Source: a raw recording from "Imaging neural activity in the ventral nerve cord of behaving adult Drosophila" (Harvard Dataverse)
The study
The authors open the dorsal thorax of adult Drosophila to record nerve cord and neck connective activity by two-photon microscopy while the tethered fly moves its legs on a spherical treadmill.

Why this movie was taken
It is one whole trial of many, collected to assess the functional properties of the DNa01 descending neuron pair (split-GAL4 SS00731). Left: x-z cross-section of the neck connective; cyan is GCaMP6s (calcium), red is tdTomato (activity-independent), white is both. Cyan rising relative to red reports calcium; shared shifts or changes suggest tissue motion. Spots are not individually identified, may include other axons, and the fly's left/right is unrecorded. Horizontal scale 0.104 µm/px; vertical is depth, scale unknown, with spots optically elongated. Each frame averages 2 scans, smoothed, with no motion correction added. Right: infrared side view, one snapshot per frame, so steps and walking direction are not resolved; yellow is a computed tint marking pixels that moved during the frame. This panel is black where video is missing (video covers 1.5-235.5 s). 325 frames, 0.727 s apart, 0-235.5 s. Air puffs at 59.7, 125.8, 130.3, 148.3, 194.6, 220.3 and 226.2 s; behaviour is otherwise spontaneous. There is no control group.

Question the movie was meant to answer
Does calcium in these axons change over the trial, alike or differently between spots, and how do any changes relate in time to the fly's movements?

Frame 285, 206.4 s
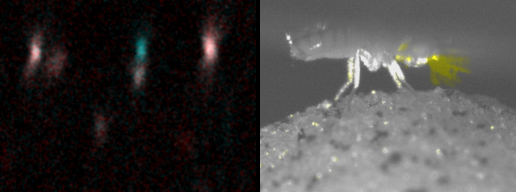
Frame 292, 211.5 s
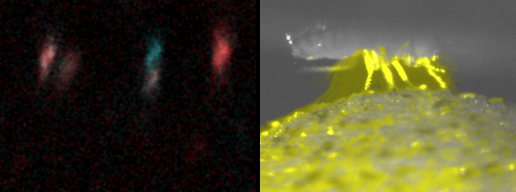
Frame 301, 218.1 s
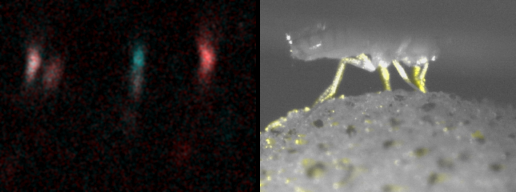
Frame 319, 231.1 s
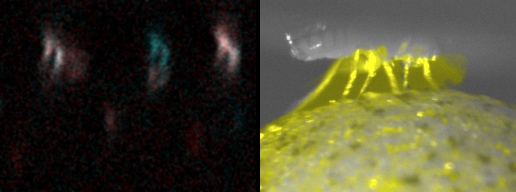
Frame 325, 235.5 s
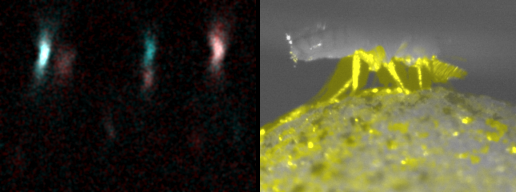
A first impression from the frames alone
The two lateral axon groups trade calcium in opposite directions without a stop. Seen: around 213-216 s and 233-235.5 s one group's GCaMP6s/tdTomato ratio climbs while the other's falls, with the legs still moving; similar reversals occur near 124 and 188-190 s. The middle profile and the patch beside the left axon keep their balance, so shared motion is a poor explanation. Known: in other work the right-left difference in DNa01 calcium follows body rotation, so a turning signal is expected. Less expected is a handover within about 2 s, close to the decay seen at full stops. Inference: if the falling side decays during walking as fast as it does at rest, its firing is probably almost shut off, not just reduced, which would suit reciprocal inhibition or a push-pull input. Alternating turns with independent drive would look similar.

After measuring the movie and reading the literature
Paired neck axons seesaw briefly during walking
While the fly keeps walking, calcium in the left and right neck axon groups sometimes moves in opposite directions within about two seconds (12 falls in this movie), but the falling side usually drops at about half the speed seen at full stops, as a partial steering signal would.

First, what could not be tested: ball yaw, silencing of one cell and full-rate traces are not available, so turning and any inhibitory mechanism are inferred. The test that could be run, decay speed, came out against general shut-off.

DNa01 neurons descend from the brain to the leg centres and are active in walking and turning. The first reader saw the two lateral axon groups trade calcium while the legs moved, and suggested that the losing side is nearly silenced.

The trade is real in three of the four stretches named. The right group falls from 1.12 to 0.66 while the left climbs from 0.95 to 1.56 at 233-235 s; at 213-216 s they swap twice (frames). The exchange at 188-190 s is slower. Near 124 s it is mainly a staggered restart. The values hold at three ROI thresholds and the patch beside the left axon stays flat, so tissue motion is a poor explanation. The middle profile is too dim in red to help. Averaging and smoothing act alike on both axons and cannot create opposite signs.

The trade is a minor part of the signal. While walking, the two sides correlate positively, at about 0.6, because both follow walking itself. Opposing windows are no more common than chance here (10 against 8), clearly more common in a second fly (14 against 7), and almost absent in two trials of a third. Only filtered or motion-corrected changes lean opposite in this movie (-0.23 and -0.45, both outside their nulls); raw changes and unfiltered drive stay inside.

Does the falling side decay as fast as at a stop? With the same criterion, stops decay at a median of 0.53 per second (17 events) and opposed walking falls at 0.26 (12 events); none of the 12 reaches the stop median. All four movies agree in direction. Opposed falls are no faster than walking falls without a rising partner. Three windows, at 213.0, 214.5 and 233.4 s, fall within the stop range and imply almost no drive; ball motion dipped in one. So drive usually drops without ceasing.

The best explanation is a shared walking drive plus a steering difference. The source paper reports only moderate left-right correlation and one-sided events with turning to that side. Later work shows that the right-left DNa01 difference tracks rotation. The nearest paper opened, PMC12279373, shows paired DNa02 cells anti-correlated in turns, reports similar results for DNa01, and proposes see-saw inputs for DNa02. The observation is therefore expected; only the decay comparison was not found in the passages read.

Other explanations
1. Independent left and right drives against see-saw input (mechanism 55:45, cannot be separated here). For independence: opposing counts match the null in main and fly2; opposed falls are no faster than other walking falls. For see-saw: negative fast or residual correlations in main and fly4.
2. Direct reciprocal inhibition between the two cells (under 10%). No test possible; published wiring for the related DNa02 puts the see-saw in upstream inputs.
3. Tissue motion or plane shift (about 5%). Both axons share the displacement, patch flat, threshold irrelevant. Slight patch mixing into the left ROI is possible.
4. Brief pauses behind the fast falls (about 10%). At 233.4 s ball motion dips to 35; at 213-216 s it does not. A shared pause would not raise the other side.
5. Noise at 0.727 s sampling (about 5% for the three fast windows). With still-period noise (0.022-0.024) raised to 0.04, a true 0.23/s fall reads 0.45/s or more in under 0.1% of simulations; walking noise was not measured and may be larger.
6. Averaging and display. Two-scan means, smoothing and an x-z section can blur fast falls and mix patch light, but act alike on both axons and cannot make opposite signs. Saturation (91 left green pixels in frame 325) would only understate the rise.

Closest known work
Nearest: PMC12279373 (opened in passages): electrical recordings in walking flies. Paired right/left DNa02 cells are anti-correlated in turns and hyperpolarised at stops; the right-left difference predicts rotation, with similar results reported for paired DNa01. It proposes see-saw input for DNa02. Same: opposing sides, common fall at stops. Differs: voltage and spikes rather than axonal calcium, measured turning, inhibition shown mainly for DNa02. What is left as new: only the comparison of walking falls with stop decays in DNa01 axonal calcium, and it argues against routine shut-off.
PMC12778575 (opened in passages): right-left DNa01 calcium difference tracks rotational velocity in 10 flies, same split line; jGCaMP7s, no decay comparison seen.
PMC6197219 (source, opened): DNa01 weakly correlated pair, turning to the same side.
PMC9605690 (opened in passages): many neck descending axons encode turning; cites asymmetric DNa01 activity.
PMC10881397 (opened in passages): head-direction cells feeding DNa02/DNa03 for steering; not DNa01 calcium.

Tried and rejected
- Shared tissue motion as the cause: rejected by the steady patch and threshold tests.
- Middle profile as a control: dropped, red too dim.
- 122-125 s as a handover: mostly a staggered restart after a stop.
- 'Falls are as fast as at stops' as a rule: rejected. Per event with the same criterion, pooled over four movies (three flies): stops n=52, 0.41/s; opposed walking falls n=36, 0.18/s; p=7e-9, a guide only because events are nested in flies.
- 'The partner's rise speeds the fall': not supported (p=0.50).
- 'Never both low while walking' as evidence for mutual suppression: 0 in every movie, but chance expects 0.5% or fewer.
- Residual change correlation (-0.45): previously set aside, now tested and outside its null, but it depends on the motion regression.

